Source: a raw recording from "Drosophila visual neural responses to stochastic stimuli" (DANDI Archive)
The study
The authors alter ion channel expression in single cell types of the fly's motion-detection circuit and ask how the timing of excitatory and inhibitory inputs relates to the speed tuning of motion detection. Mi1 neurons are excitatory medulla inputs to the direction-selective T4 cells, which detect moving light edges.

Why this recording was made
It is one of many in the collection, which includes control and manipulated flies, and was not chosen for what it shows. This is a control (Mi1_GC6f, female, no manipulation listed). Mi1 neurons in the optic lobe of a living fly express GCaMP6f, brighter when calcium rises, imaged by two-photon (930 nm). There is one grey fluorescence panel. The clip lasts 59.69 s (195 frames, each averaging 4 raw frames, about 0.31 s apart), so faster changes are blurred. Timing assumes the file's 13 Hz rate; its series header says 3 Hz, taken as an error. The session used visual stimuli, but what was shown during this clip is not stored. Stored frames appear already motion-corrected, which can leave black margins and jumps; stripes or uniform flicker are probably stray stimulus light. Contrast is fixed, with light smoothing; bleaching is uncorrected. Scale is not recorded; orientation may be rotated or mirrored.

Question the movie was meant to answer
Does Mi1 calcium fluorescence change over time during a visual stimulus session in a control fly, and if so, where and how?

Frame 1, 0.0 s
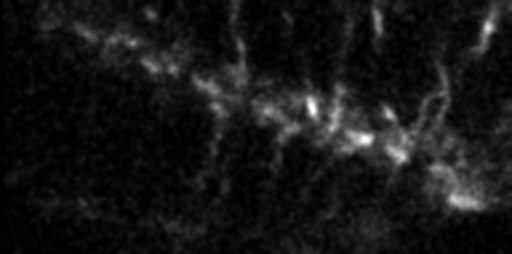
Mi1 neurons repeat once per column across the medulla, so neighbouring cells sample neighbouring points of the fly's visual field. From other work, each receives mainly L1 lamina input, inverts it so that brightening depolarises the cell, and sends a neurite down its column with arbors in layers M1, M5 and M9-10. In M10 it releases acetylcholine onto T4 dendrites, which compare it with slower or spatially offset excitation and with inhibition to detect the direction of moving light edges. Mi1 timing therefore helps set T4 speed tuning, and this control shows calcium handling with no listed manipulation.

Here the arbors of many Mi1 cells line up as one oblique, patchy layer. Thin neurites join it from one side, one of them forking just before it, and fainter processes leave on the other toward a dim second band. That fits a column neurite linking two arbor layers, possibly M5 and M9-10, though one frame cannot settle which.

GCaMP6f is uneven: a few compact varicosities are much brighter than neighbouring arbors and most connecting neurites. They may hold more calcium, or simply more indicator, more membrane or better focus. This frame is only a starting level; activity must be judged from change.

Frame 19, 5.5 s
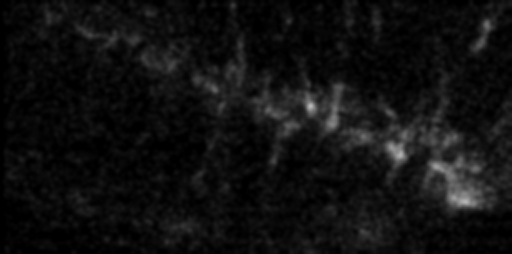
Mi1 calcium probably moves in opposite directions along the arbor layer at first. Within about 1.8 s the arbors at the far end drop to about half, several neurites on that side fade with them, and a varicosity toward mid-layer falls by almost half. It recovers only partly at 3.1 s, when the forked neurite is fully back, and is dimmest at 5.5 s. Meanwhile its neighbour nearer the bright end and the outermost terminal gain about 40%, peaking at 4.0 and 3.1 s, before they dim too.

A fall within about a second fits closing voltage-gated calcium channels, with pumps and exchangers clearing calcium and GCaMP6f unbinding it. From other work, local darkening makes L1 release more glutamate, which inhibits Mi1 through chloride channels. Columns viewing different places could therefore quiet or stay active separately, but the stimulus is unknown.

Bleaching or a drop in illumination cannot brighten one end while the other dims. Tissue tilt can, and the neurites fading with the far arbors would fit it, although those neurites carry GCaMP6f too and may be losing calcium with their arbors. By 5.5 s nearly the whole layer is dimmer, so a shared focus change or calcium loss probably adds to the late decline.

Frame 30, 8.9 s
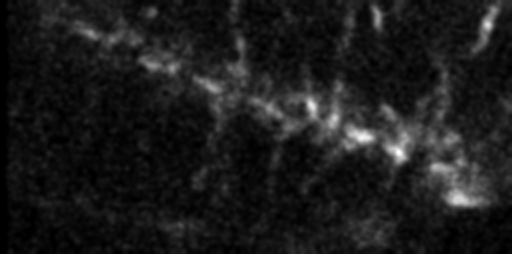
Mi1 calcium probably rose in two stages. From about 5.5 to 8.0 s the far arbors and the neurites on their side nearly double, while the bright end of the layer changes little. Then, between 8.6 and 8.9 s, a much faster gain reaches the middle and bright end: the varicosity toward mid-layer almost doubles and its neighbour gains more than half. The outermost terminal does not exceed its own level at 6.2 s, so the gain is uneven, and the dark tissue between processes brightens far too little for stray light to explain it.

From other work, local brightening reduces L1's glutamate release and relieves Mi1 of inhibition, although other inhibitory synapses share this role, because Mi1 keeps its light responses when it alone loses the glutamate-gated channel [PMC6845231]. Depolarisation then opens voltage-gated calcium channels, and GCaMP6f can report this within a few hundred milliseconds. Input reaching the far columns first and the others later would give this order, but the stimulus is unknown.

Focus is another possible cause, because neurites outside the layer brighten as well, and the fast gain is seen at only one time point. The recovery does mean that bleaching alone cannot explain the earlier dimming.

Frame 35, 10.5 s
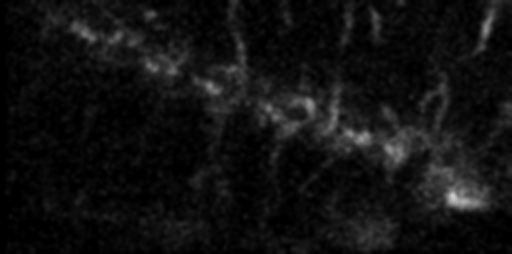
The rise at 8.9 s now looks more like a real Mi1 calcium transient. The two adjacent varicosities brighten further, peak near 9.2 s, then fall over about 1.3 s and are dim by 10.5 s. Their rise took roughly 0.6 s or less, so onset is faster than decay. That fits brief calcium entry through voltage-gated channels followed by pumping, exchange and buffering. From other work, GCaMP6f usually decays in well under a second, so the slow fall may mean that depolarisation waned gradually rather than stopping at once.

The outermost terminal stays bright longer, while arbors at the far end of the layer gain little. Columns viewing different points in space could receive different input, but the stimulus is unknown.

Focus still contributes: the forked neurite brightens at the same peak, and by 10.5 s a mid-layer arbor appears as a ring. The last dimming, shared by arbors and several neurites, may therefore be partly movement.

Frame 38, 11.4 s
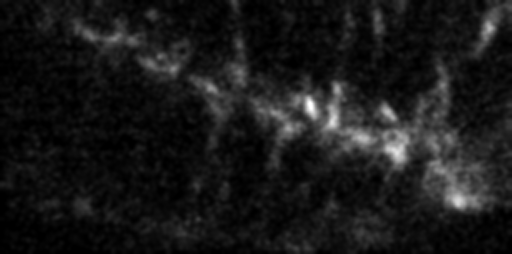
Mi1 calcium probably rises again in the neighbouring columns toward the brighter end of the layer, about two seconds after the 9.2 s peak. Little changes by 10.8 s, then many arbors brighten together at 11.1 s. By 11.4 s the mid-layer varicosity, the short neurite beside it and a small varicosity just outside the layer are brighter still, while one arbor between them is already past its 11.1 s maximum. The far end gains briefly at 11.1 s and slips back, so the columns do not share one time course.

A second rise in much the same region would fit renewed depolarisation and calcium entry, perhaps from another round of visual input, but two rises do not establish a rhythm.

Movement is a serious alternative for individual sites: the mid-layer ring becomes a compact bar by 10.8 s, before the main rise, and the outermost terminal changes shape without clearly brightening. The shared rise at 11.1 s is therefore better evidence for calcium than any single varicosity.

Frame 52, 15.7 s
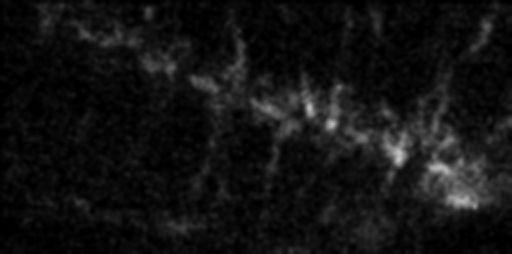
The second Mi1 calcium rise built into a longer response and then ebbed. It is strongest at 12.9-13.5 s, and the gain is largest in the varicosity nearer the outermost terminal, the terminal itself and the arbor just inside it, which end 40 to 80% above their 11.4 s levels. The varicosity toward mid-layer hardly rises further, so neighbouring columns differ. All decline by 15.7 s to a dim state. The far end gains little and also dims late.

A fall spread over more than two seconds is slower than GCaMP6f usually decays, so calcium entry probably waned gradually as depolarisation subsided. Mi1 signals largely with graded potentials, so voltage-gated channels could stay partly open throughout. From other work, Mi1 GCaMP6f in the output layers answers a 5 s light step with a transient and then a plateau [PMC6845231], so a response of this length is plausible, but the stimulus here is unknown.

The neurites do not settle whether focus contributes. Between 12.9 and 14.2 s the forked neurite and those outside the layer lose as large a share of their signal as the main varicosities do. They may be losing calcium with their arbors, or the whole tissue may be drifting out of focus.

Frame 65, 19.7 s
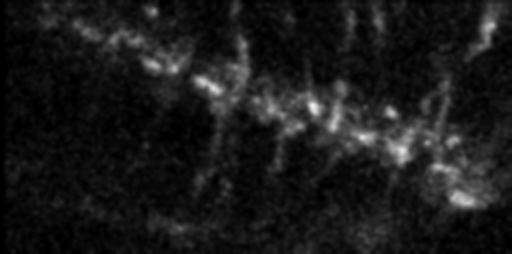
Mi1 calcium probably recovers first in the far columns, well before the bright end. From 16.0 s the far arbors, the arbor where the mid-layer neurite joins and several neurites on that side climb fairly steadily, nearly doubling by 19.4 s. The bright end does not follow: the outermost terminal continues to sag until about 17.8 s, and its neighbouring varicosity stays low until 19.1 s. At 19.4 s the middle and bright end step up by about a quarter to a half, and this holds at 19.7 s.

The far end also brightened ahead of the bright end before the 8.9 s rise. Columns may therefore be depolarised in order along the layer, each opening voltage-gated calcium channels as its own input arrives. An object or light edge passing over neighbouring viewpoints could do this, but the stimulus is unknown.

Tilt that brings the far end slowly into focus is the main rival, because neurites there gain alongside the arbors. The tissue also shifts at 19.4 s, so better focus may add to that step. The brief dip at 16.0 s, when many neurites blur, is probably focus as well. A bright-end rise that outlasts the shift would favour calcium.

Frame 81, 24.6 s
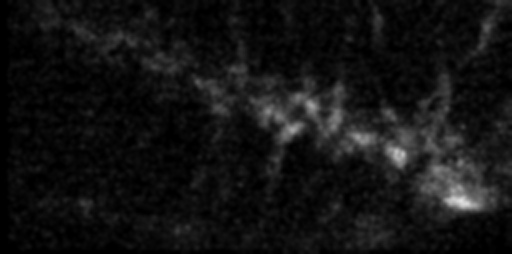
The third Mi1 rise outlasts the tissue shift, moving toward the bright end as the far end drops out. The two neighbouring varicosities and the mid-layer peak together at 21.2 s and lose a quarter or more within one time step. They then recover from 23.1 s, and at 24.0 s the mid-layer, the varicosity nearer the outermost terminal and the terminal itself are strong together, before the mid-layer dims by 24.6 s. The brief peak at 21.2 s looks partly like better focus, because neurites sharpen with it, but the signal returning for another second or more suggests continued depolarisation and calcium entry.

The outermost terminal lags the others: it is low from 20.3 to 22.2 s, then stays bright from 23.1 to 24.6 s. Its column may receive its input later because it views a different point in space; the stimulus is unknown.

The far arbors fall abruptly at 21.5 s and are at their lowest by 24.6 s, together with neurites on their side. The early gain at the far end therefore ended just as the bright end became strong, as it did in the second response. That order could be a travelling input, or a slow tilt that carries focus from one end to the other.

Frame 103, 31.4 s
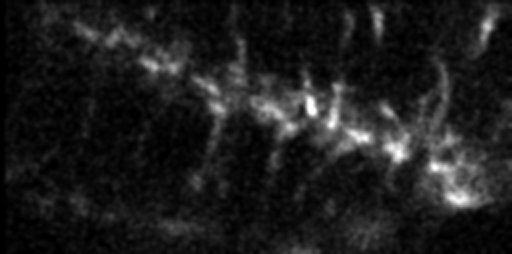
Mi1 calcium probably rises again across many columns at the end of this interval, about ten seconds after the third rise. Before that, the bright end stays strong until 25.8 s and then collapses to a low by 26.8-27.1 s, which ends the outermost terminal's sustained signal. Several neurites dim with it, so focus may contribute. From 28.0 to 30.2 s the far arbors climb to about their highest level so far, while the bright end stays moderate and dips again at 30.5-30.8 s.

The jump itself takes only about 0.6 s: by 31.4 s the two neighbouring varicosities have more than doubled and the arbor just inside the outermost terminal has tripled. A rise this fast fits renewed depolarisation opening voltage-gated calcium channels. The far end leads and the bright end follows, as in the two previous cycles, which supports a recurring input that reaches the columns in order; the stimulus remains unknown.

Neurites and the deeper band also brighten at 31.4 s. Depolarisation along whole columns could do this, but so could better focus. The neurites now visible running toward that band strengthen the two-layer column reading.

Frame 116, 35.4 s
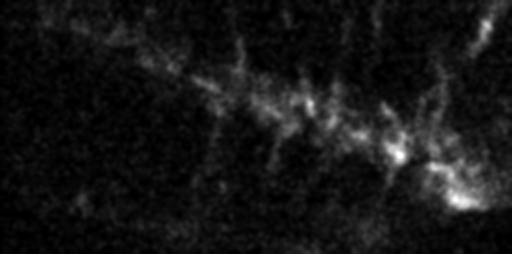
Calcium in the Mi1 columns declines out of step after a peak at about 31.7 s. The far arbors fall first, losing over 40% by 32.3 s. The mid-layer varicosity and the short neurite beside it stay bright until 32.6 s, then fade, ending well below their starting level by 35.4 s. The varicosity nearer the outermost terminal does the opposite: it weakens to 32.6 s, then climbs to a maximum at 35.1 s, and the outermost terminal dips at 32.6 s and is strong from 34.2 to 35.1 s. The response thus moves along the layer from the far end toward the terminal over about three seconds, as in the previous two cycles.

Bleaching or uniform light changes would not drive parts of one layer in opposite directions, so some columns probably received later or renewed depolarisation while calcium entry waned in others. Input arriving in order across visual space could do this, but the stimulus is unknown.

Tissue tilt remains a real alternative. By 35.4 s almost every site drops within one time step, including far arbors, the forked neurite and the deeper band, and that shared step is probably focus.

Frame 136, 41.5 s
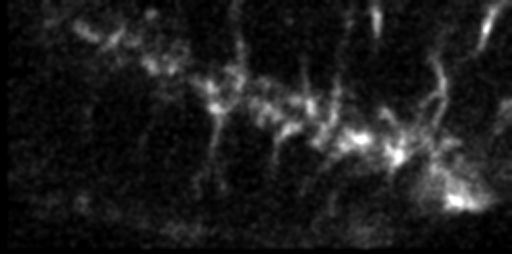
Calcium at the bright end of the Mi1 layer first ebbs, then probably rises again across many columns. The outermost terminal and the adjacent varicosity rebound at 36.0 s and are clearly weaker by 37.5 s. Both stay mostly low through 40.9 s, apart from a partial flicker at 38.2-38.5 s, which fits waning calcium entry and clearance. The far arbors recover meanwhile, partly by 36.6 s and further by 40.3-40.6 s, so once more the far end strengthens while the bright end is low.

Between 40.9 and 41.5 s the bright end jumps. The outermost terminal and the varicosity beside it regain at least their 35.4 s levels, while the neighbour toward mid-layer reaches about twice its own. The arbor just inside the outermost terminal does not regain its compact bright form. This fits renewed depolarisation of differing strength. It comes about ten seconds after the 31.4 s jump, which itself came about ten seconds after the third rise, so the responses now look rhythmic. A stimulus that repeats at that interval is the likeliest guess, though it is not recorded.

The tissue also shifts near 41 s, and neurites on both sides of the layer sharpen, so better focus probably adds to this rise.

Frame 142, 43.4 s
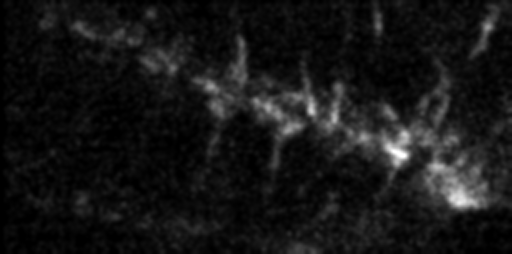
Calcium in the Mi1 columns peaks and ebbs in sequence after the 41.5 s rise. The varicosity toward mid-layer is high by 41.5 s, sags slightly, peaks again at 42.5 s, then loses more than half by 43.4 s. Its neighbour nearer the outermost terminal strengthens by 41.8 s, also peaks at 42.5 s, but stays high through 43.1 s and drops only in the last time step. Part of it reaches the top of the display range, so its plateau may hide smaller changes, though the later drop is real. The far arbors, which were strongest around 41.5 s, fade through the same interval.

A signal held for over a second suggests continued depolarisation and calcium entry in the second column while entry waned next door. Input that arrives or ends at different times could cause this, but the stimulus is unknown.

That one varicosity falls between 42.5 and 43.1 s while its neighbour hardly changes makes improved focus alone a weaker explanation for the response. Focus still matters in the decline: the forked neurite fades from 42.8 s, and arbors and neurites dim together at 43.4 s. That last shared drop could be calcium clearance, tissue movement or both.

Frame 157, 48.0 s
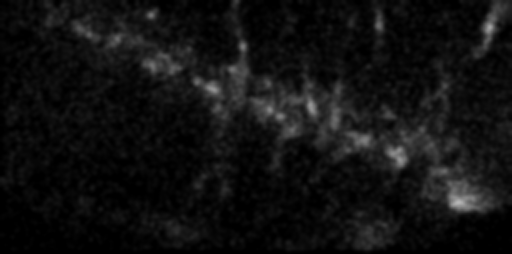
Calcium in the Mi1 columns rises once more, then falls to a sustained low, so the drop at 43.4 s was a dip within the response rather than its end. From 43.7 s both neighbouring varicosities recover, and mid-layer arbors and the short neurite beside them follow by 44.0-44.3 s. The varicosity toward mid-layer has fallen to about 40% of that by 45.5 s, while the one nearer the outermost terminal fades more gently and keeps over half. At 45.8 s that varicosity and the outermost terminal rebound by 40 to 50% within one time step, whereas the far arbors and mid-layer gain less, and the terminal stays strong until 46.2 s. The bright end is thus again the last part to quiet, which fits later or longer depolarisation there; the stimulus is unknown.

The forked neurite is crisp in this response and sharpens again at 45.8 s, so focus may enlarge both, and the shared dimming at 45.5 s includes neurites. However, several neurites outside the layer recover by 47.1-47.4 s and far arbors roughly double from their 45.5 s low, while the main varicosities stay dim. Either calcium is returning in the far columns first, as before earlier rises, or the tissue is tilting that end back into focus.

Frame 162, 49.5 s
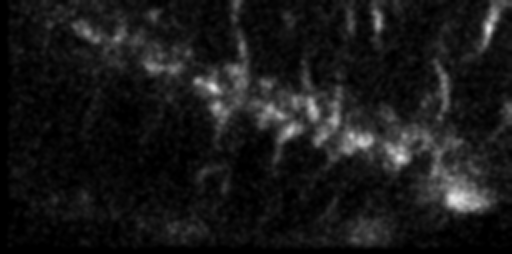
Mi1 calcium may be rising again, beginning in the columns between the far end and mid-layer. The arbor where the mid-layer neurite joins and the neurites on that side have been strengthening since the 45.5 s low, while the two main varicosities stay dim until 49.2 s. The outermost terminal recovers by 49.2 s. At 49.5 s mid-layer arbors, both neighbouring varicosities, the terminal and the joining arbor all step up by about 30 to 65%, and the far arbors gain less.

Earlier cycles also began with the far side, followed by the bright end, so this may be the start of the next recurrence, with depolarisation opening calcium channels as input returns. The stimulus is unknown.

The full gain is seen only at the last time point, and the tissue has just shifted. The column neurite near the outermost terminal, the forked neurite and fine processes toward the deeper band all sharpen with it, so better focus probably contributes. The shift alone is not a full explanation, because shifts of similar size at 2.5 and 6.5 s brought no such rise.

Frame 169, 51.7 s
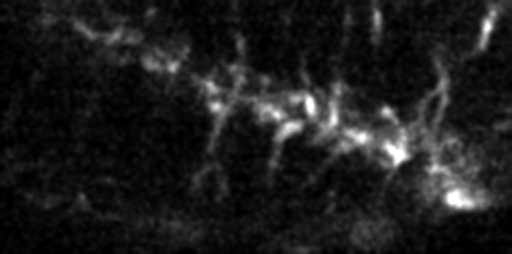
Mi1 calcium rises in steps and then strongly through the middle and bright end of the layer. At 49.8 s arbors and several neurites slip back together, which is probably focus, but they stay above their 49.2 s levels. By 50.8 s the varicosity toward mid-layer nearly matches its later maximum, and far arbors and the joining arbor are bright too. After another shared dip at 51.1 s nearly everything jumps at 51.4 s, including far arbors and outer neurites. At 51.7 s the two ends part: the far arbors and outer neurites drop back, while the varicosity nearer the outermost terminal, the terminal itself and the small varicosity outside the layer brighten further.

This fits depolarisation reaching the far columns first and the bright end later, with voltage-gated calcium channels opening in turn. The 51.4 s jump comes about ten seconds after the one at 41.5 s, so the recurrence holds; a repeating stimulus would explain it, but none is recorded.

Focus clearly contributes to the short dips and steps: near the outermost terminal a neurite resolves into two branches by 51.1 s, before the jump. A mid-layer column neurite fades on its outer side as nearby arbors brighten, so uniformly sharper focus is insufficient, though tilt remains possible.

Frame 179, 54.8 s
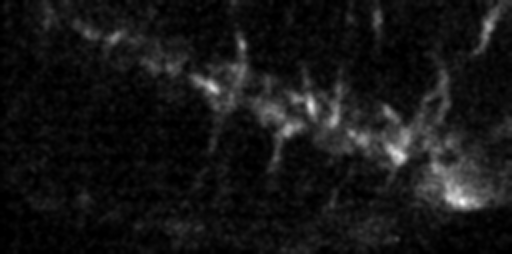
Mi1 calcium probably ebbs in stages after the 51.7 s rise, with a partial rebound in some columns. The varicosity toward mid-layer is already weaker by 52.3 s, while its neighbour nearer the outermost terminal peaks at 52.0 s and declines more slowly. This is the same order as after the 42.5 s peak and at 43.7-45.5 s, so depolarisation and calcium entry may regularly last longer in that second column, although focus or local differences in calcium clearance could also contribute.

At 53.5 s the mid-layer varicosity gains about a third and the varicosity toward mid-layer recovers slightly, while the longer-lasting varicosity dips; the latter regains a little by 53.8 s. Opposite changes at one moment fit brief renewed depolarisation in some columns better than a uniform light change; the stimulus remains unknown. The arbor where the mid-layer neurite joins also strengthens until 54.5 s. Most of these sites then dim together at 54.8 s, neurites included, which is probably partly focus.

Tilt remains plausible: processes toward the deeper band fade early, that joining arbor becomes compact from 52.6 s, and the outermost terminal grows more diffuse.

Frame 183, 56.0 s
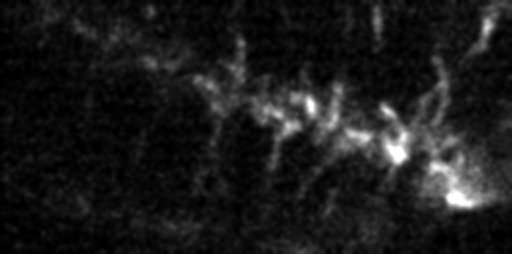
Mi1 calcium probably rises again toward the bright end of the layer, building over about a second rather than jumping. The varicosity nearer the outermost terminal is brighter by 55.1 s, pauses at 55.4 s, then climbs to its interval maximum at 56.0 s, 60% above 54.8 s. The outermost terminal also strengthens and becomes compact again, while the varicosity toward mid-layer rises slowly until a clear gain at 56.0 s. The column that usually stays bright longer therefore also starts first here, consistent with earlier or stronger depolarisation opening its calcium channels; the stimulus is unknown. This is a second wave within the same cycle, since only about four seconds have passed since the last peak.

The far side does the opposite: the arbor that had become compact at 52.6 s is diffuse and dim by 56.0 s, and the far arbors stay at their low level. Gain at one end with loss at the other could be input moving along the layer, as in earlier cycles, or tissue tilt. The forked neurite does not separate these, because it brightens by about 40% alongside the varicosity next to it. That could be calcium spreading through the same column or better focus at that end.

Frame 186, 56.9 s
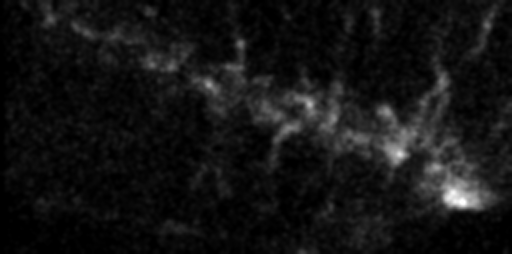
Mi1 calcium probably falls quickly after the 56.0 s rise, with the bright-end columns ebbing almost together. The two neighbouring varicosities are still strong at 56.3 s, weaken by 56.6 s and are dim by 56.9 s. The usual order, with the one nearer the outermost terminal clearly outlasting its neighbour, is less distinct here. A mid-layer varicosity stays compact until 56.6 s, then drops within one time step. Most of this loss takes about 0.6 s, close to GCaMP6f's own decay, so calcium entry may have stopped abruptly rather than waning as it seemed to after 12.9 s. The outermost terminal dims less, perhaps because its column remains depolarised; the stimulus is unknown.

Focus is a strong alternative. The far arbors brighten at 56.3 s but fall back by 56.9 s along with everything else, processes toward the deeper band fade by 56.6 s, and the outer neurites lose about a third or more between 56.6 and 56.9 s. A drop shared by arbors at both ends and by neurites is what a move out of focus would give, so that last step is probably partly focus loss.

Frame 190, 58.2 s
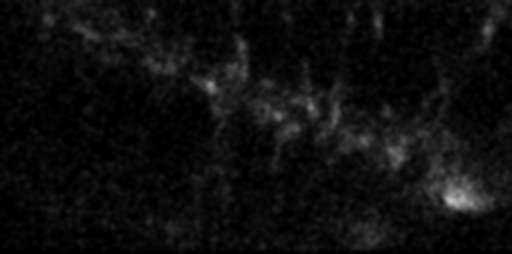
Calcium in the brighter-end Mi1 columns probably keeps falling toward a low level, so the drop at 56.9 s was not the end of the decline. The varicosity nearer the outermost terminal dims from 57.2 s, briefly looks compact at 57.5 s, then weakens further by 58.2 s, and the small varicosity just outside the layer also fades. This longer tail weakens my suggestion that calcium entry stopped abruptly. Depolarisation may instead have subsided gradually, with residual calcium still being cleared; the stimulus is unknown.

The outermost terminal remains the brightest site, though it too declines, which fits higher standing calcium or simply more indicator there.

Tilt probably exaggerates the loss: the branched neurite near that terminal nearly disappears by 58.2 s, while toward the far end a compact arbor holds its signal and a fine process running from it toward the deeper band becomes traceable from 57.5 s. No new shared rise appears.

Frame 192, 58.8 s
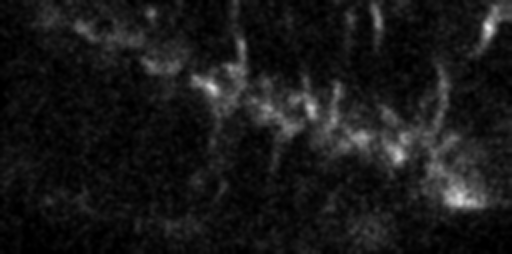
Mi1 arbors brighten again along the whole layer, and a return to better focus probably explains much of this, with a calcium rise possible on top. Both neighbouring varicosities roughly double between 58.2 and 58.8 s with no clear order between them. The arbor where the mid-layer neurite joins doubles too, and the far arbors gain more than half. The far side strengthened ahead of the bright end in earlier cycles, so some of this gain may be returning calcium in those columns, but the stimulus is unknown.

Focus is a strong rival because the branched neurite beside the outermost terminal, nearly lost at 58.2 s, returns as a continuous process by 58.8 s, and neurites outside the layer sharpen. The outermost terminal gains only about a fifth and looks narrower, so its column shows little sign of renewed calcium entry. The neurite's quick return also suggests that the low signal at 58.2 s owed more to tissue movement, and less to slow calcium clearance, than I proposed.

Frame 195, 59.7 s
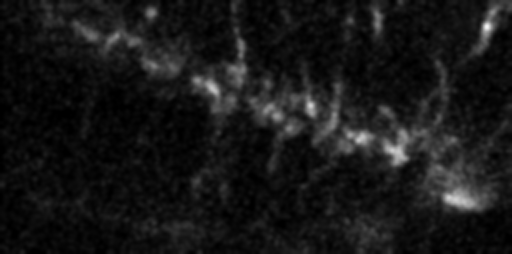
Mi1 arbors dip together and rebound along the whole layer, and focus probably explains most of this, with a calcium rise possible in some columns. By 59.4 s the two neighbouring varicosities, mid-layer arbors and several neurites have all blurred and dimmed. At 59.7 s most return within one time step, fine processes sharpen even among the far arbors, and the varicosity nearer the outermost terminal resolves into a branched bouton. Both neighbours now exceed their 58.8 s levels, while the branched neurite beside the terminal is fainter than it was then. That mismatch weakly favours renewed depolarisation and calcium entry, but tilt could also cause it, and the clip ends before persistence can be tested.

Overall, Mi1 fluorescence does change, and the main pattern is a recurrence about every ten seconds. The far arbors brighten first and the bright end follows two to three seconds later, with quicker flickers on top that neurites largely share. A repeating input that reaches the columns in order is the likeliest cause of the slow pattern. Without the stimulus record, it cannot be assigned to vision, and slow tilt is not excluded.

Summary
Mi1 neurons carry light-increment signals down the medulla columns to T4 cells. From other work, reduced L1 glutamate release during brightening helps Mi1 depolarise, together with other inhibitory inputs [PMC6845231], and the resulting calcium entry supports acetylcholine release. Here GCaMP6f reports calcium in an arbor layer spanning many columns, with neurites linking it to a dim deeper band.

The arbors brighten and dim about every ten seconds. At the bright end, signal is high at about 9-15, 20-26, 31-36, 41-46 and 51-57 s, with fast onsets near 8.9-11.1, 31.4, 41.5 and 51.4 s, and low near 7, 17, 27-31, 37-41, 46-49 and 57-58 s. The far arbors follow the same rhythm but lead by two to three seconds: they recover while the bright end is still low and fade while it is strong. Quicker dips and steps shared with the neurites, such as those at 49.8 s and from 58.2 s, are probably focus. Brightness recovered repeatedly, so bleaching did not dominate.

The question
Yes for fluorescence, and probably for calcium. The change is rhythmic: a period near 10.2 s accounts for about half of the variation at the outermost terminal and nearby arbors, and a third to two fifths at the far end. Timing shifts along the layer, from the far end first to the outermost terminal last. Each bright-end response lasts about five seconds and itself flickers.

Two things favour calcium over focus. The arbors keep almost the same fine shape in bright and dim phases while bright-end signal differs about 1.5-fold, and the size of tissue shifts does not predict brightness. Opposite changes at 32-35 s and out-of-step decline at 42-43 s also argue against uniform light or bleaching. However, neurites dim as much as varicosities after 12.9 s, so they are no independent focus check, and slow tilt remains possible.

The same period of about ten seconds dominates or is prominent in three other control flies and in two flies with Mi1 knockdowns. That points to a shared external cause, most simply a repeating stimulus, but an instrument cycle could also do it. Without stimulus times, the movie cannot show visual responses.

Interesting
1. Brightening passes along the layer, with far arbors leading the bright end by two to three seconds. Neighbouring columns view neighbouring points, so a slowly moving pattern could cause this; tilt could mimic it. Confidence is high in the order and moderate in calcium as the cause. Reverse the stimulus direction and see whether the order reverses, with a static red marker to track focus.

2. A ten-second rhythm appears across flies and genotypes. I am fairly sure of the rhythm, less sure that it is visual. Change the stimulus period, and record in darkness and under constant light; a visual rhythm should follow the stimulus and an instrument cycle should not.

3. Of two neighbouring varicosities, the one nearer the outermost terminal outlasts the other after the 42.5, 44 and 52 s peaks, but barely after 56.0 s, and lags it by roughly half a second overall. Its column may receive later input or clear calcium more slowly. Confidence is low to moderate, partly because its peaks reach the display ceiling; map both receptive fields, then compare decays after identical flashes.

